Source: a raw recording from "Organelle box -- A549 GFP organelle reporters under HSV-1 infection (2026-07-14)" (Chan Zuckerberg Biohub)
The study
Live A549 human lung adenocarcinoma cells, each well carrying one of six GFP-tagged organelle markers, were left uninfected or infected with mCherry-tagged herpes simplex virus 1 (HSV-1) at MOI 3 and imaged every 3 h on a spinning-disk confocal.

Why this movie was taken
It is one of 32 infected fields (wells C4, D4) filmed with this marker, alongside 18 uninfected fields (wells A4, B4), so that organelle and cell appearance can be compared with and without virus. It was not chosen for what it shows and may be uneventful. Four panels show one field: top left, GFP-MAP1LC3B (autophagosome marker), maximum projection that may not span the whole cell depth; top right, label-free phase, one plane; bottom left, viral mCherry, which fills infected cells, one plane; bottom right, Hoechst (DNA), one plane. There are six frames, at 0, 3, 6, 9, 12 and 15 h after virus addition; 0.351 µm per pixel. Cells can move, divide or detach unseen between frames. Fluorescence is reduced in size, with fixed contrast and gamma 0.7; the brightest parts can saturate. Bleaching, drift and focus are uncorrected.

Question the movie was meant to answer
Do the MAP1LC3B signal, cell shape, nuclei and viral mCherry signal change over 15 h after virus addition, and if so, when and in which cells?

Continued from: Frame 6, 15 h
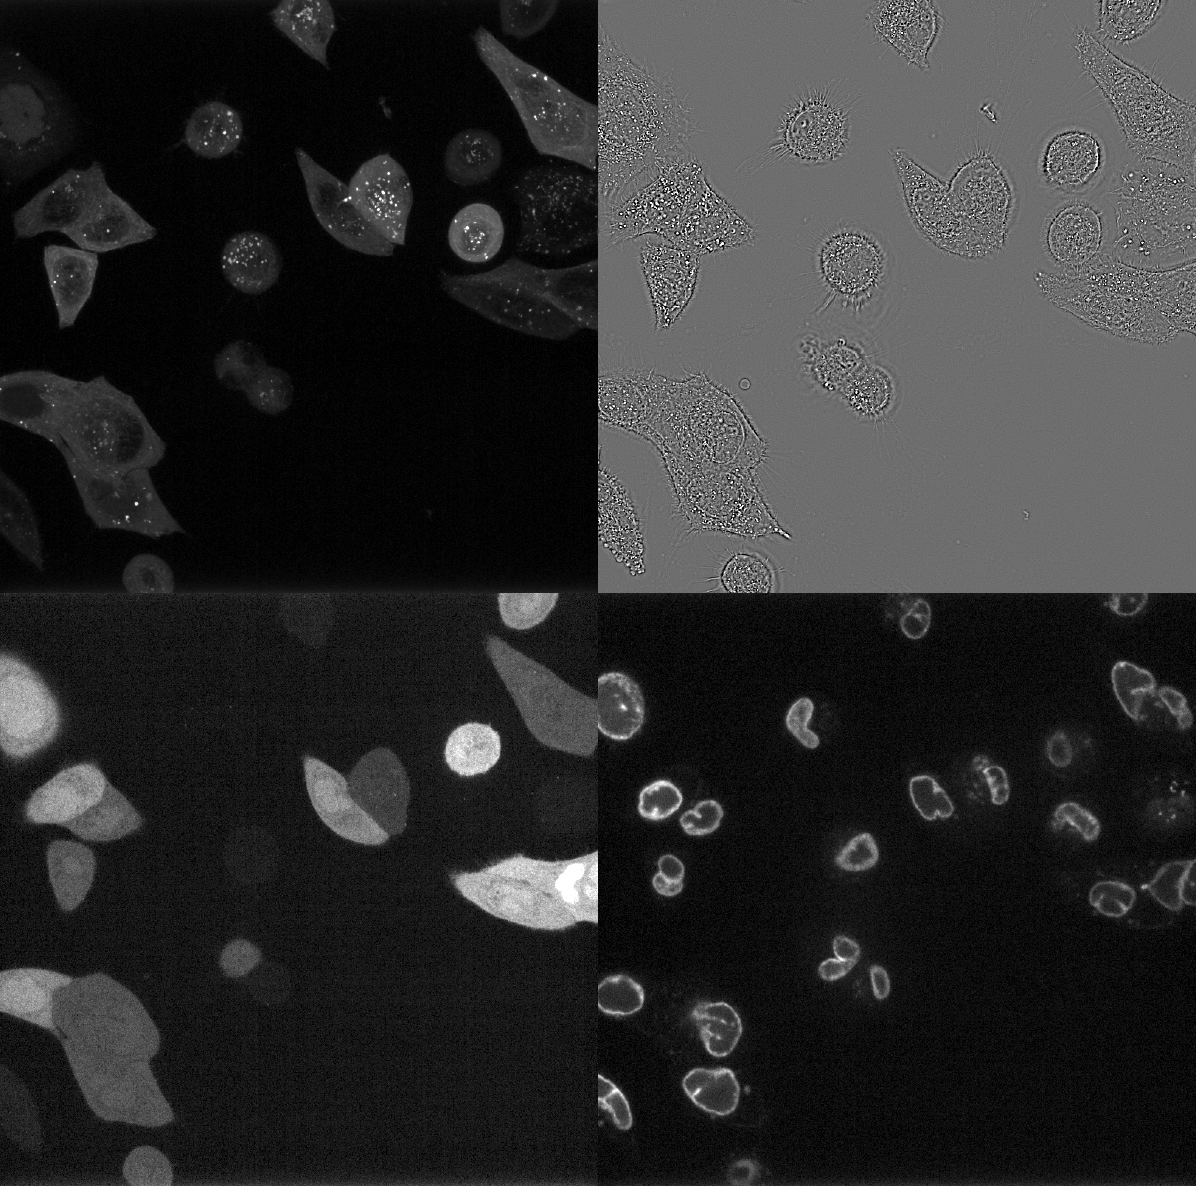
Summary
HSV-1 must deliver its genome to the nucleus and express genes before its reporter appears, so mCherry marks cells already well into infection. It was absent at 0 and 3 h, detectable in about six cells at 6 h, and then strengthened and appeared in more cells through 15 h. Onset was staggered by many hours, perhaps reflecting virus dose, entry time or host permissiveness; in other work, onsets differed by more than 3 h even at MOI 5 (PMC5671993).

The cells began narrowing by 3 h, and many were rounded with retraction fibres by 6–9 h. Their cover fell from 55% of the field to about 25% by 9 h, with few nuclei lost. Some later re-spread, so contraction was not simply a step toward death, and no wave of lysis was seen. From 6 h, and widely by 9 h, Hoechst shifted from filled, textured nuclei to thin rims, probably because replication compartments displaced chromatin (PMC6832731).

MAP1LC3B puncta became conspicuous in some cells by 3–6 h. They later thinned in several strongly mCherry-positive cells, as expected if virus restrains autophagy, although faster clearance would look similar.

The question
The movie answers it largely. The mCherry change is clear: none at 0–3 h, onset at 6 h, then rising intensity and more positive cells at 9, 12 and 15 h. Nuclear change is also clear, with Hoechst rims in most positive cells by 9 h and some reporter-negative ones. Cell shape changes by 3 h, before mCherry, and correlates poorly with it cell by cell. Three uninfected fields show none of this: their cells keep spreading, to about 90% cover by 15 h, divide, and keep filled nuclei without mCherry. Two other infected fields also contract, so virus is the likely cause. MAP1LC3B changes are mixed: puncta thin in several positive cells from 9 h but persist in others, including negative ones. Typical MAP1LC3B intensity within cells halves here but stays at 75–92% in the uninfected fields, so bleaching probably explains only part of the dimming. Autophagic flux cannot be read from puncta.

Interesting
1. Chromatin rims may reveal infection before mCherry. The compact cell has a rim from 9 h without detectable reporter, while the central sphere gains its rim as faint mCherry appears at 15 h. The beaded cell lacks both. Confidence is moderate, since focus affects Hoechst. ICP4 or ICP8 staining after imaging, with z-stacks, would test it.

2. Between 12 and 15 h the left-edge cell's nucleus fills with MAP1LC3B while its cytoplasm dims and its chromatin clears to a rim, with nuclear mCherry unchanged. In other work GFP-LC3 did not enter HSV-1-infected nuclei (PMC12294389), so this one cell may have an altered nuclear envelope. Confidence in the redistribution is high, in its cause low. A lamin marker or an inert fluorescent protein would test it. Separately, mCherry forms a bright body inside one right-edge nucleus from 12 h, and some nuclei in other infected fields also hold mCherry foci; ICP8 co-staining would show whether these are replication compartments.

3. At the upper right, two separate cells at 9 h share one outline with two nuclei and equal mCherry from 12 h. Two touching lower-left cells also differ in mCherry at 9 h and match by 12 h, though MAP1LC3B still shows a border between them. Sharp steps persist at other contacts. This could be local fusion, or overlap and independent convergence. Confidence in fusion is moderate for the first pair and low for the second. A membrane dye plus photobleaching one cell would show whether they share cytoplasm.

